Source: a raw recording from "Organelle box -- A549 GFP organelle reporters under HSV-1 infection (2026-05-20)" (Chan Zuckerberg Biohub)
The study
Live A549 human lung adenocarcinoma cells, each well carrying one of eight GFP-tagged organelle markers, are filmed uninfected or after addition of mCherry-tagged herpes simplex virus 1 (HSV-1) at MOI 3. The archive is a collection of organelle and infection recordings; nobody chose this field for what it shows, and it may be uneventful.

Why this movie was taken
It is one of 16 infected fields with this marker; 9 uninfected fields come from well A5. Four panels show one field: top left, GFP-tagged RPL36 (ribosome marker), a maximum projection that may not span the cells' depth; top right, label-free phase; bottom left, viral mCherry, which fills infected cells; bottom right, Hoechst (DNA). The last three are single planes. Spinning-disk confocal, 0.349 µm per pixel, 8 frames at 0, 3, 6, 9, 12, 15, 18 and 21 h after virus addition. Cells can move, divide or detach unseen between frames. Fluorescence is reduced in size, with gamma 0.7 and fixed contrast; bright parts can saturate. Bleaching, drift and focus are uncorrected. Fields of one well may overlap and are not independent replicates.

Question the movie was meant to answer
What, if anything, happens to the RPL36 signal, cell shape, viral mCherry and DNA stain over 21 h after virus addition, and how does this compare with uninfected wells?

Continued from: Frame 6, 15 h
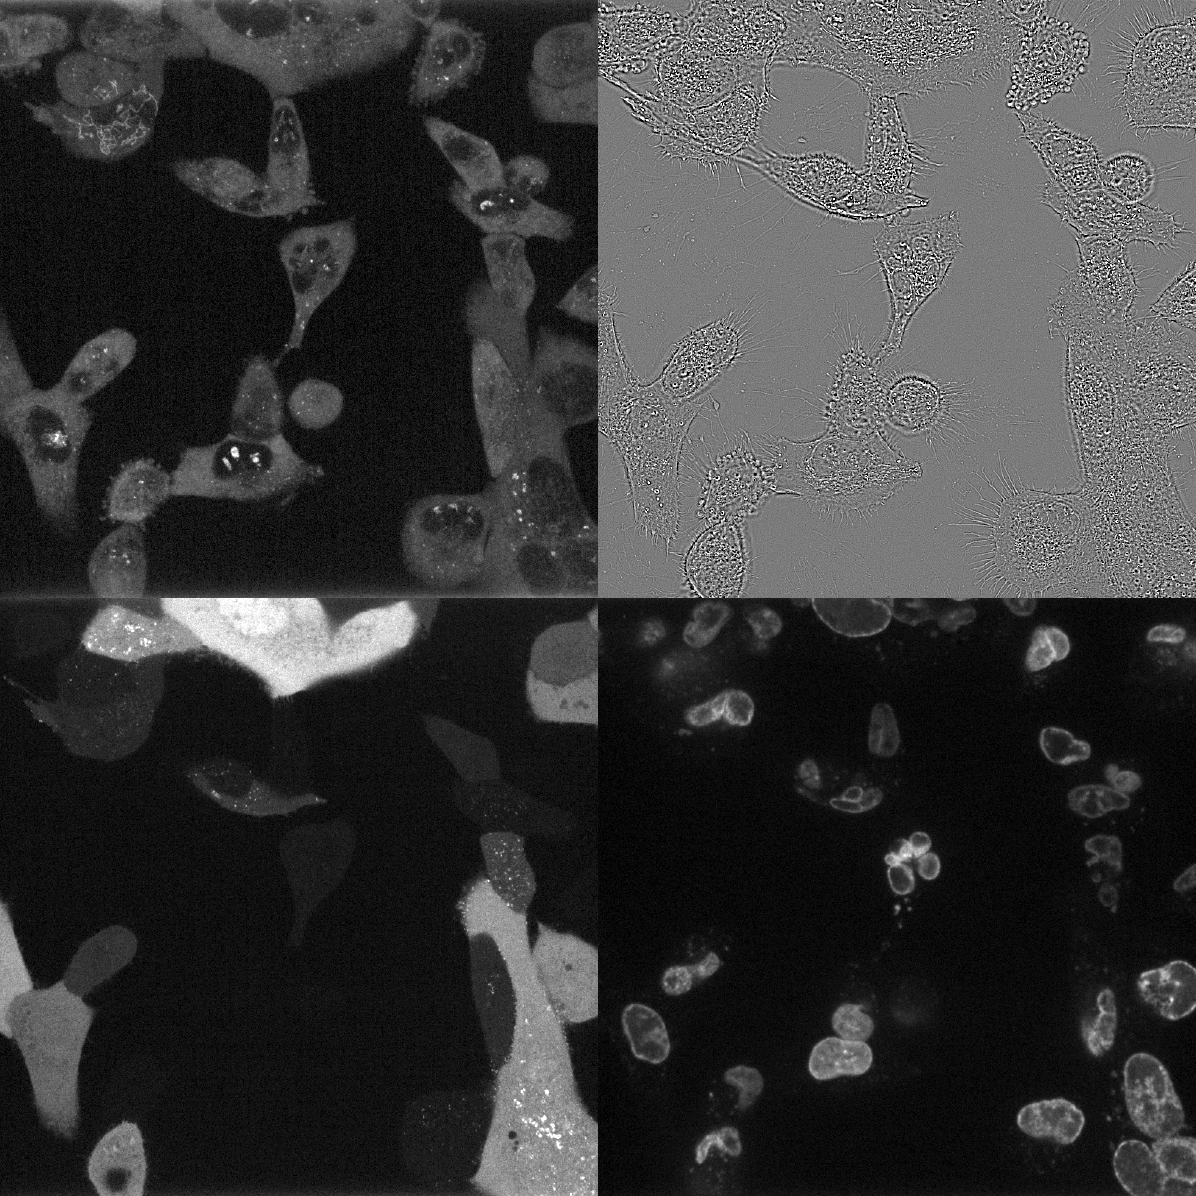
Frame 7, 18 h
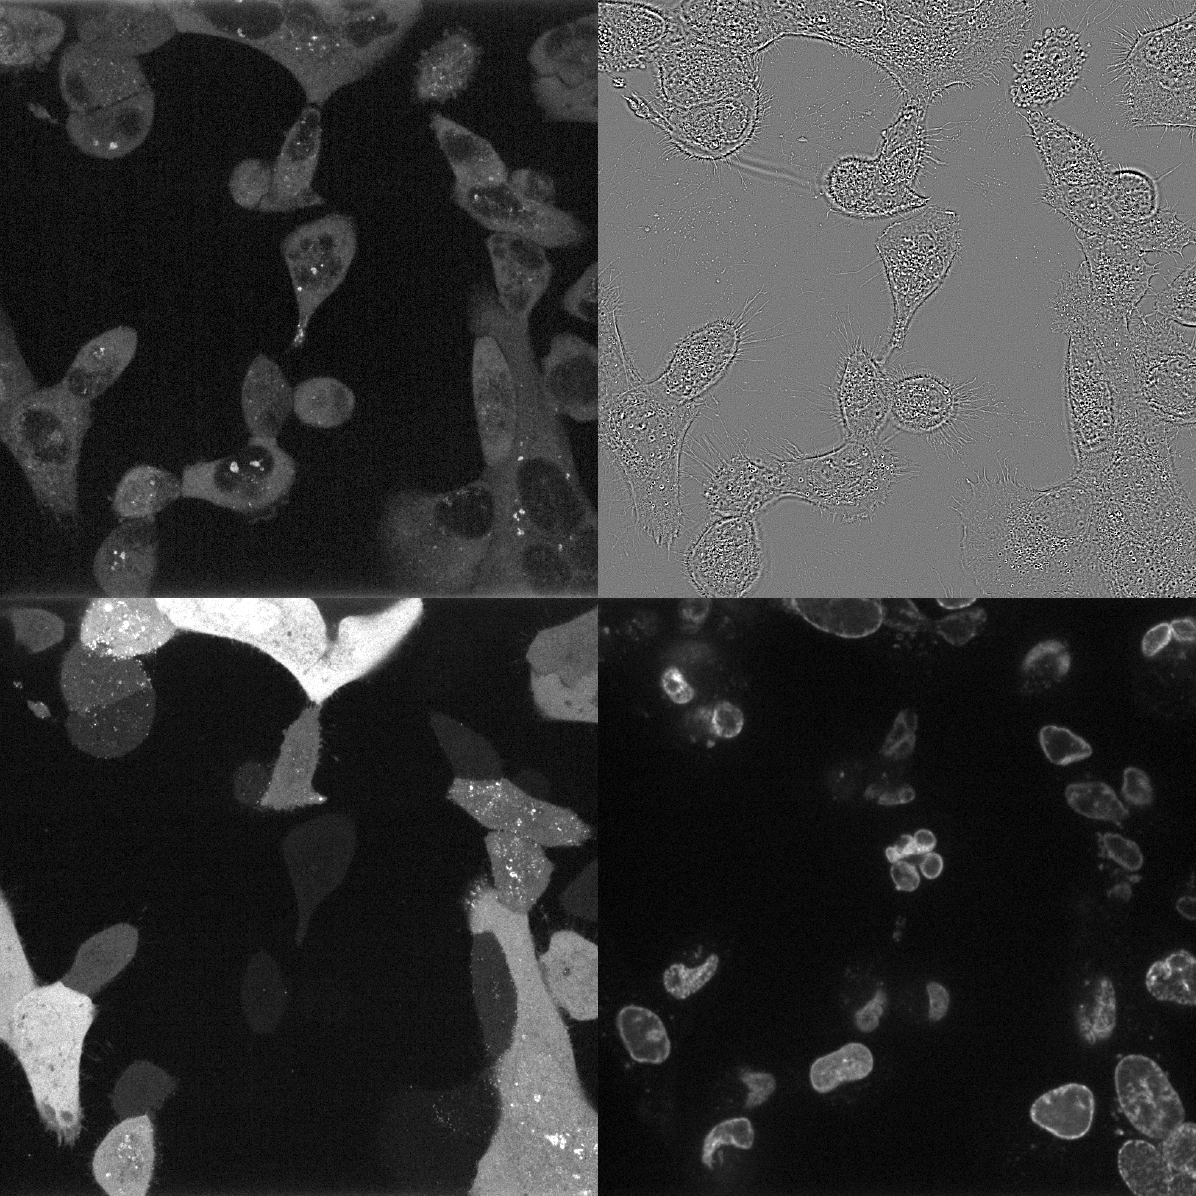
Infection is now taking down the nucleolar end of ribosome production in more cells. On the right, the cell that kept bright RPL36 nucleoli at 15 h has lost them while its mCherry climbed from barely visible to strong and punctate. The left-edge cell follows the same order: its nucleolus has faded to weak specks, after chromatin margination and with mCherry still rising. Nucleolar loss can therefore lag margination. The lower-right cell has respread and its fragmented spots are mostly gone, yet its reporter stays faint despite a sharp DNA rim, so mCherry level is a poor gauge of nuclear stage.

The central cell still lacking detectable mCherry keeps bright nucleoli and textured chromatin, a useful internal contrast. Its upper neighbour is now faintly positive. The nearby rounded cell has partly relaxed, arguing against committed death.

The upper-left RPL36 threads have vanished as those cells rounded, so they were transient or lay in a cell that moved. Cytoplasmic RPL36 persists, so existing ribosomes are probably retained.

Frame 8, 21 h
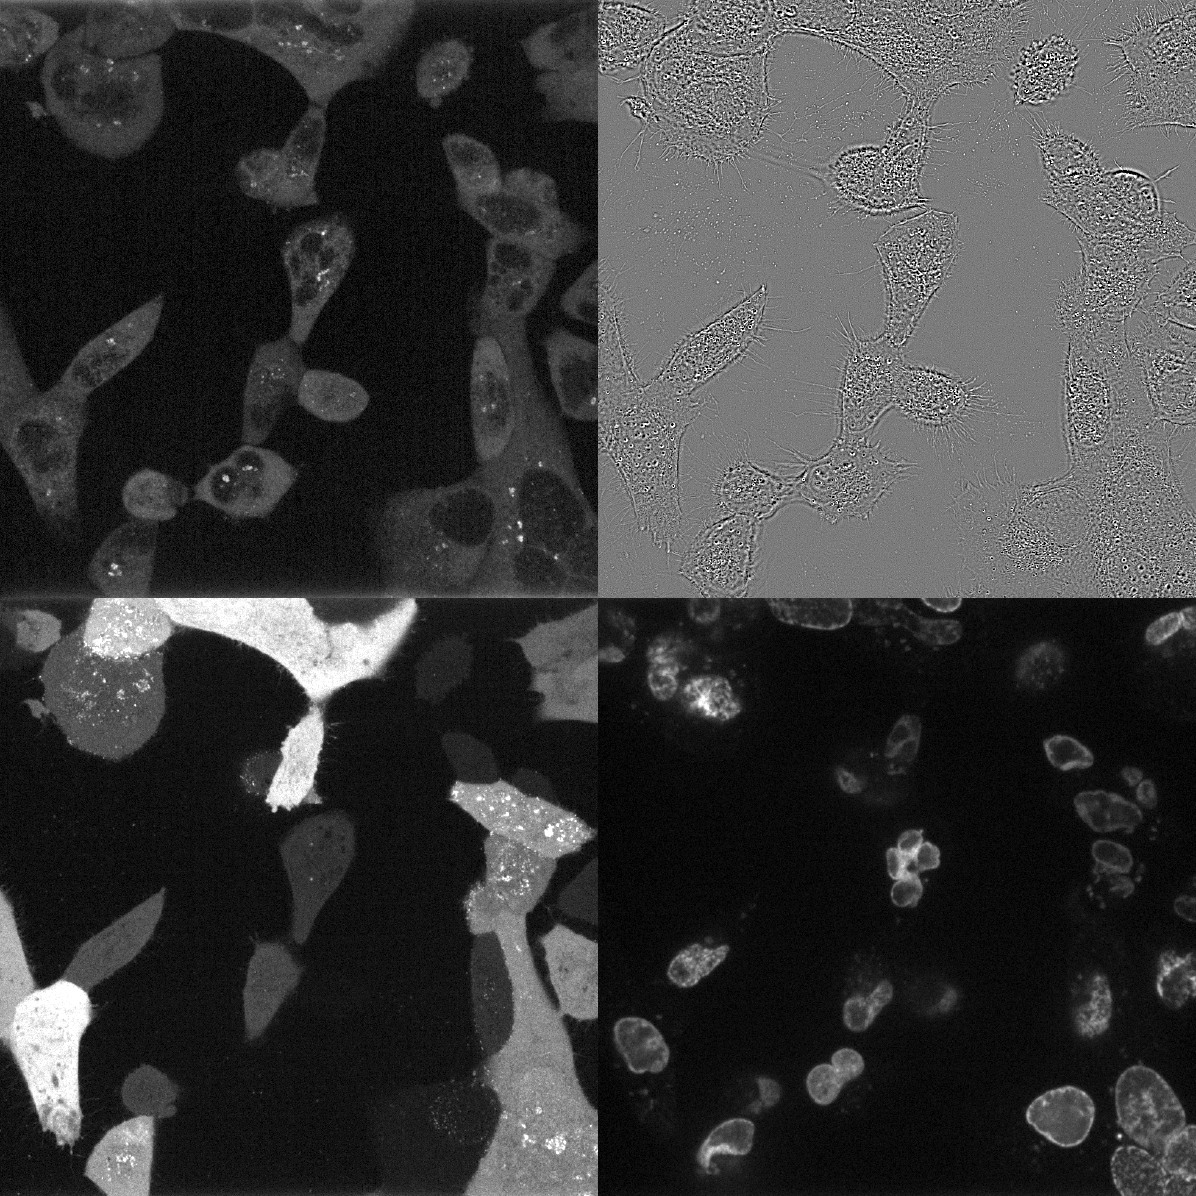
Infection is still intensifying at 21 h, with no mass lysis. The narrow cell attached to the top cell goes from moderate to near-saturating mCherry, a rise of more than threefold. The central multilobed cell and its lower neighbour brighten, and the rounded upper-right cell becomes clearly positive, so reporter onset remains staggered.

At upper left, two apposed cells whose mCherry differed about twofold at 18 h, with a sharp boundary in both mCherry and RPL36, now form one broad profile containing two DNA bodies. The boundary is gone and the levels are nearly equal. Fusion is the more likely reading, since HSV-1 can fuse cells, but respreading with overlap cannot be excluded. Bright mCherry puncta have grown in several strongly positive cells, perhaps as vesicles or aggregates. Fine puncta over two faint cells could be material shed by neighbours.

The mCherry-dark lower-central cell still keeps bright RPL36 nucleoli and textured chromatin. Its nucleus, indented in earlier frames, is again clearly two-lobed. Uninfected fields at 21 h also contain many lobed nuclei, so lobing is poor evidence of infection. Those fields are nearly closed, with bright nucleoli, no DNA rims and no mCherry, which ties the retraction, nucleolar loss and margination seen here to the infected well. Cytoplasmic RPL36 persists, so infected cells retain ribosomal protein after losing prominent nucleoli.

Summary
RPL36 joins the 60S ribosomal subunit in nucleoli and is exported to translate mRNA, a pool that HSV-1 needs for its own proteins. At 0 h the spread cells showed both ends of this route: nucleoli and ribosome-filled cytoplasm. At 3 h many nucleoli were sharper, as in uninfected cells. By 6 h lamellae had retracted, while mCherry was only just above background in one cell at the right margin. From 9 h the reporter rose cell by cell, reaching most cells by 21 h.

DNA rims around darker interiors became clear at 12 h and common by 15 h, consistent with replication compartments displacing host chromatin. Prominent nucleoli fragmented or disappeared in most mCherry-positive cells from 12 to 21 h, probably because ribosome assembly was disturbed; in other work HSV-1 redistributes several nucleolar proteins, partly through viral UL24 [PMC3019417]. Cytoplasmic RPL36 persisted but fell to about half, part of which is bleaching or focus. Cells narrowed, rounded and sometimes respread, and gaps widened without mass lysis. One mCherry-dark central cell kept bright nucleoli to 21 h.

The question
RPL36 shifts from bright nucleoli to a more even, dimmer distribution with scattered spots (0 and 6 h versus 15 and 21 h). Cells retract by 6 h and separate further by 12 h. Viral mCherry is undetectable at 0–3 h, barely detectable in one cell at 6 h, obvious at 9 h, then rises unevenly to near saturation in some cells. DNA changes from textured to rimmed or coarsely granular at 12–21 h.

Three uninfected fields (one well) and two other infected fields give the comparison. Uninfected cells spread until they cover about 82–86% of the field by 21 h, while coverage here falls from about 54% to 41%. Their typical nucleolus-to-cytoplasm RPL36 ratio at 21 h is 1.7–2.2, against 1.3 here; in another infected field it falls from 1.7 to 1.2. Uninfected cells stay mCherry-negative, show no DNA rims, and one is dividing at 21 h. Cytoplasmic RPL36 drops 22–29% without virus and about half here, so only the excess may be viral. Hoechst dims in both. Early nucleolar sharpening and lobed nuclei occur without virus, although lobing is more frequent here late on. Retraction, nucleolar loss and margination are therefore associated with infection, within the limit of one well per condition.

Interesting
1. Nucleolar loss can lag chromatin margination. The left-edge cell had rimmed DNA and a shrinking nucleolus at 15 h, which had nearly faded by 18 h. In the lower-right cell the nucleolus fragmented as its rim was only beginning, so the order varies. Moderately sure for these cells; test with frequent z-stacks, an ICP8 marker and nascent rRNA labelling.

2. RPL36-GFP formed a threadlike network in an upper-left cell at 15 h, gone by 18 h. It could be aggregated tag, ribosomes on a remodelled organelle, or a fluorescent structure unrelated to RPL36. The threads are clear, their identity is not; test with untagged RPL36 staining, organelle markers and correlative electron microscopy.

3. Cells may fuse. At the top, two cells with a mCherry step at 9 h share one nearly even profile at 12 h. At upper left, a twofold step and an RPL36 boundary at 18 h are gone at 21 h. The lower-right positive area contains several nuclei from 12 h, and large mCherry-positive areas with several nuclei also occur in the other infected fields. Fusion could let virus spread directly, but overlap or earlier multinucleation could explain each case. Moderate to low confidence; test by mixing differently labelled cells, with membrane staining and a gB-blocked control.

